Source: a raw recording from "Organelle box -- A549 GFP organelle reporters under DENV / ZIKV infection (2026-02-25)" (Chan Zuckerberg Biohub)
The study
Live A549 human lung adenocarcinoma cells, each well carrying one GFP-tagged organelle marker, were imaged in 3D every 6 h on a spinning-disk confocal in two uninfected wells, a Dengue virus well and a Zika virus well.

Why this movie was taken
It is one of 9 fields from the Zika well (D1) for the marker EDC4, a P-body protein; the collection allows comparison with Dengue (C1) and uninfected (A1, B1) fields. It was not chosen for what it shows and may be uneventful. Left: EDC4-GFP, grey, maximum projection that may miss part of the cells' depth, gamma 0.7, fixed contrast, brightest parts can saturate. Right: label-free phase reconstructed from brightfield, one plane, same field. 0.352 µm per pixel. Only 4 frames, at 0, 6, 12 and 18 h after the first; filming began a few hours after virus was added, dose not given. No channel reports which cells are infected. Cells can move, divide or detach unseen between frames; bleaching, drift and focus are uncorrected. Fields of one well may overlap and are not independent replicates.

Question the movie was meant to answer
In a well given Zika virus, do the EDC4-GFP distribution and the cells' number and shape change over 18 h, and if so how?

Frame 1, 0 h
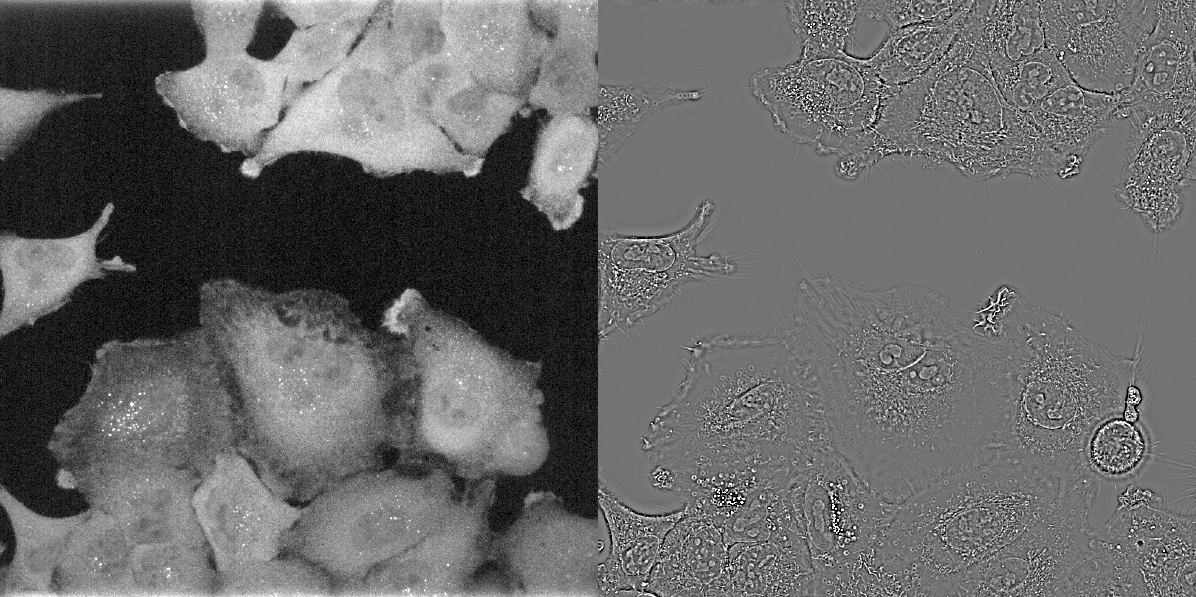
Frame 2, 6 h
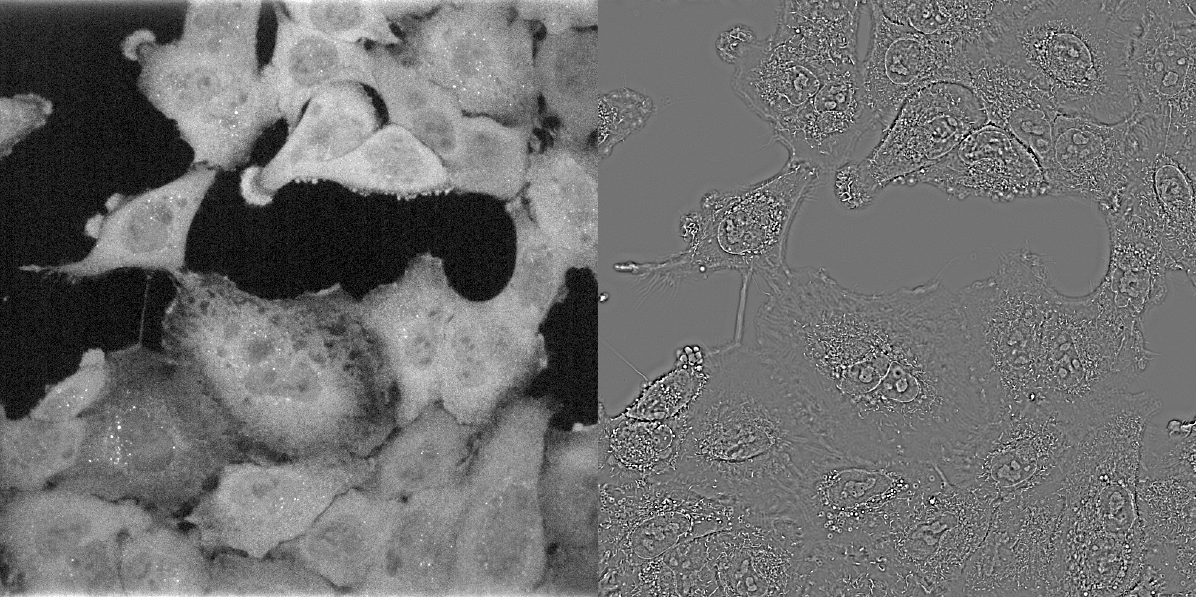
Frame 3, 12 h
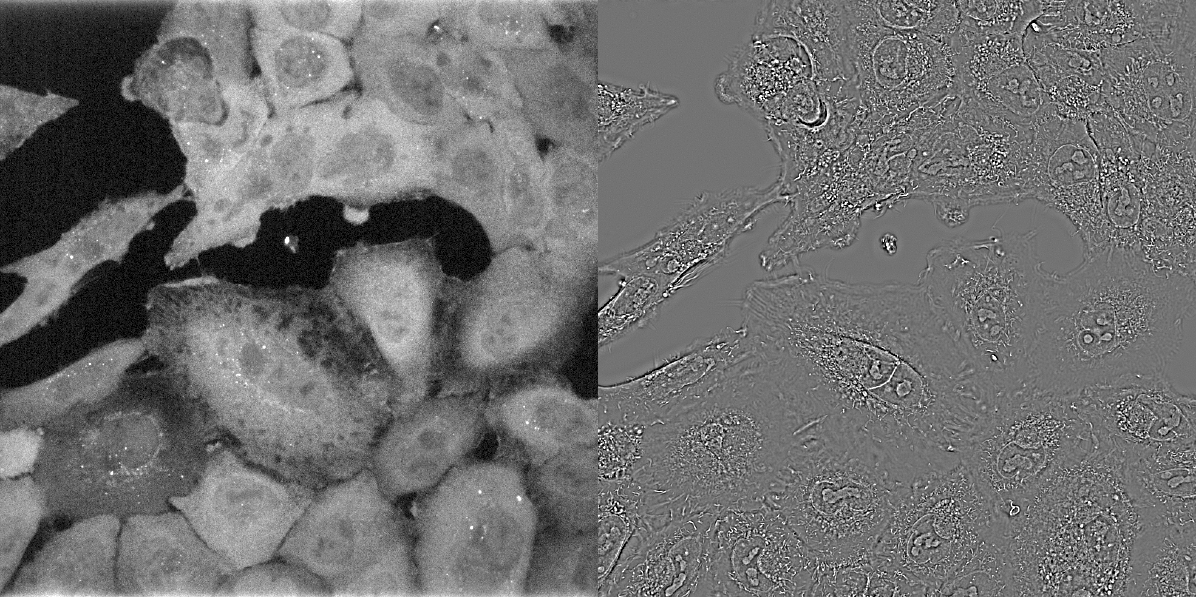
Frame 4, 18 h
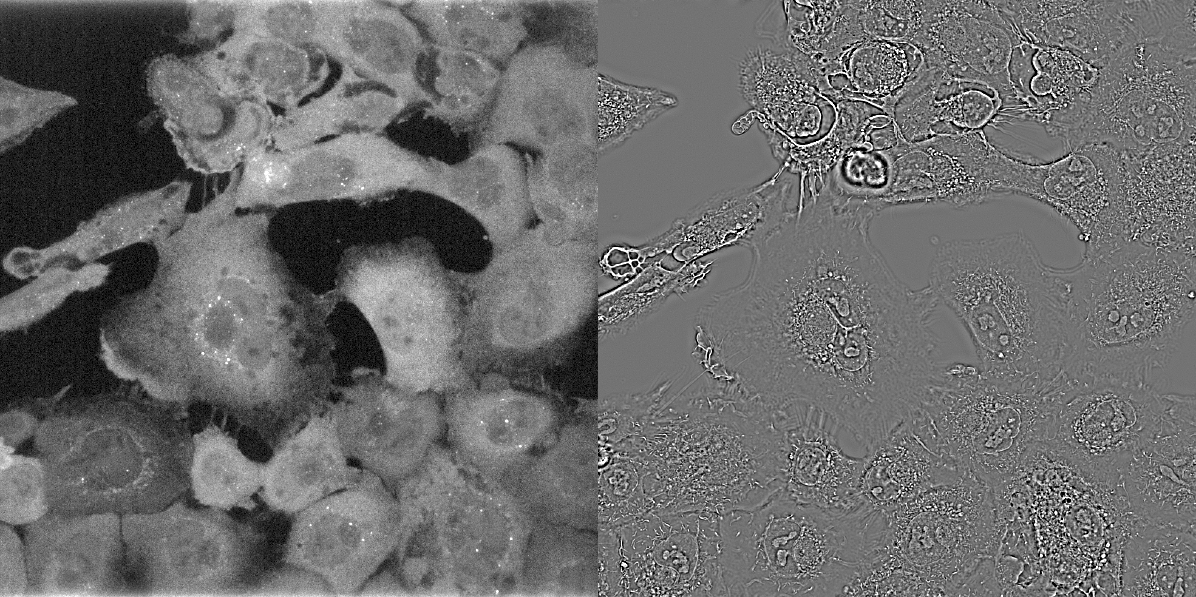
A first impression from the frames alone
Vacuole-like spaces take the form of crescents capping a round nucleus or perinuclear body. Seen: sharp phase rims and EDC4-poor crescents appear in one cell at 12 h and at least four at 18 h, often as curved caps around a round body rather than many scattered bubbles. Inference: large ER-derived vacuoles indenting the nucleus fit Zika cytopathology described elsewhere. The cap geometry also allows a dilated perinuclear space, a macropinocytic or lysosomal vacuole, or a cell-in-cell structure in which the crescent is the entotic vacuole. Which compartment swells is unresolved.

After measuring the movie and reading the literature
Clear crescents wrap the nuclear region, Zika well
By 18 h, a few cells in the Zika-exposed well (about four in this field) have clear curved spaces beside a rounded body that seems to hold the nucleus; these look like the vacuoles already known for Zika virus, but some are plain gaps between cells and others could be.

The tests that would settle this were not available: no z-stack, no nucleus count inside the rims, and no membrane or infection marker. What follows is shape, brightness and counts.

In the upper island of this Zika-well field, clear curved spaces lie beside one rounded body at 12 h and about four cells at 18 h, by eye. They appear in both the EDC4-GFP and the phase images. They are not all one thing. Two dark shapes, including the darkest arc, fall to background GFP (residual 0.02) and are gaps between cells. Five sites on the four cells keep 0.19-0.30 at their darkest point, which fits a vacuole with cytoplasm above or below, but also a neighbour lying over a gap. Phase rims do not help: one gap has rims as strong as any crescent.

The first reader's cell-in-cell alternative is live for the earliest crescent. At 12 h it divides a dimmer body (0.38) from brighter material (0.57), and two nuclei lay side by side there at 6 h. Near two other crescents, line-like fibres suggest cells pulling apart.

The other fields favour vacuoles. In ZIKV_2 at 18 h about four cells, by eye, contain clear lobes divided by thin septa and curved round a nuclear body. ZIKV_5 has mainly bubbles. A count of rimmed holes at 18 h gave 12, 27 and 22 in three Zika fields against 1, 0 and 1 in two uninfected and one Dengue field, at all nine settings in the same direction. At 12 h this field is not separated from one uninfected field. The count covers holes of any shape, some of them cell-edge hits, and the Zika fields are one well, so neither the cap shape nor the virus as cause is tested by it.

My reading is ordinary Zika vacuolization, about 65% across the three Zika fields and about 50% for this field's four cells. The nearest paper opened is a review describing ER-derived vacuoles and paraptosis-like death (PMC6971992); similar vacuoles are reported in neural progenitors and myoblasts. What might be new is only the crescent arrangement in live A549 cells, and the primary vacuole report could not be opened to check its images. A report of a microtubule cage round the nucleus and replication vesicles in infected A549 cells is a lead for why caps form, not evidence here. The record has no paper. The existing z-stacks, and the NCLN and ATP1B3 wells named in the record, could separate ER vacuoles from gaps and cell-in-cell spaces.

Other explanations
1) Gaps between overlapping or retracting cells: shown for two dark shapes here; about 25% for the four crescent-bearing cells, lower in ZIKV_2. 2) Cell-in-cell or one cell indenting another: about 35% for the upper-left site (unequal GFP at 12 h; two nuclei at that place at 6 h; a body in a smooth cup at 18 h), about 20% for this field as a whole. 3) Within the vacuole reading, macropinosome or lysosome instead of ER: about 30%, untested. 4) Dilated perinuclear space: about 5%; enclosed bodies often look granular as well as nuclear, but no nuclear marker was seen. 5) A well effect other than virus (health, medium, handling): about 15%, cannot be excluded with one Zika well. Crowding alone is unlikely, since uninfected2_3 is near-confluent at 18 h and has 1 rimmed hole.

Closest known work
Nearest opened: PMC6971992 (passages read), a review stating that Zika-infected cells form extensive ER-derived vacuoles and die in a paraptosis-like way. Same: large cytoplasmic vacuoles. Left as new: only the crescent arrangement beside a rounded nuclear body in live A549 cells. Its primary source, Monel et al. 2017 (PMC5470047), could not be opened, so its images may already show this shape. PMC9555206 (opened): vacuoles in Zika-infected neural progenitors by EM; other cell type. PMC7508361 (opened): vacuoles with nuclear alterations in myoblasts at 48 h; other cell and time. PMC7697661 (opened): autophagic vacuoles in neural progenitors. PMC13288479 (opened): in A549 cells with West Nile or Zika virus, replication vesicles cluster beside the nucleus and a microtubule cage surrounds both; no vacuoles in passages read. PMC5915449 (opened): perinuclear Zika factories in Vero cells; no crescent vacuole found. PMC10754076 (opened): no match for the words searched.

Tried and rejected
Hole count without a phase-rim test: 88, 116 and 75 in Zika fields at 18 h against 55, 48 and 48, a weak separation. Strong-phase pixel fraction rises in Zika fields (0.67 to 2.04% in ZIKV_8) but includes dead or rounded cells. Rim strength as a vacuole test failed on gaps. Cell-level prevalence and cap-versus-bubble classification were not measured. ZIKV_1, uninfected2_7, uninfected1_2 and DENV_0 were not opened because of the five-movie limit. Projection: yes, it could make part of this. A maximum projection can hide or shrink spaces and let a cell over a gap mimic a vacuole. The phase panel is a single plane, so the shapes are not created by projection alone, but it cannot show whether a space is inside one cell. No sign that saturation, background drift or excerpting explains the 18 h rise; six-hour gaps prevent following a crescent's formation.

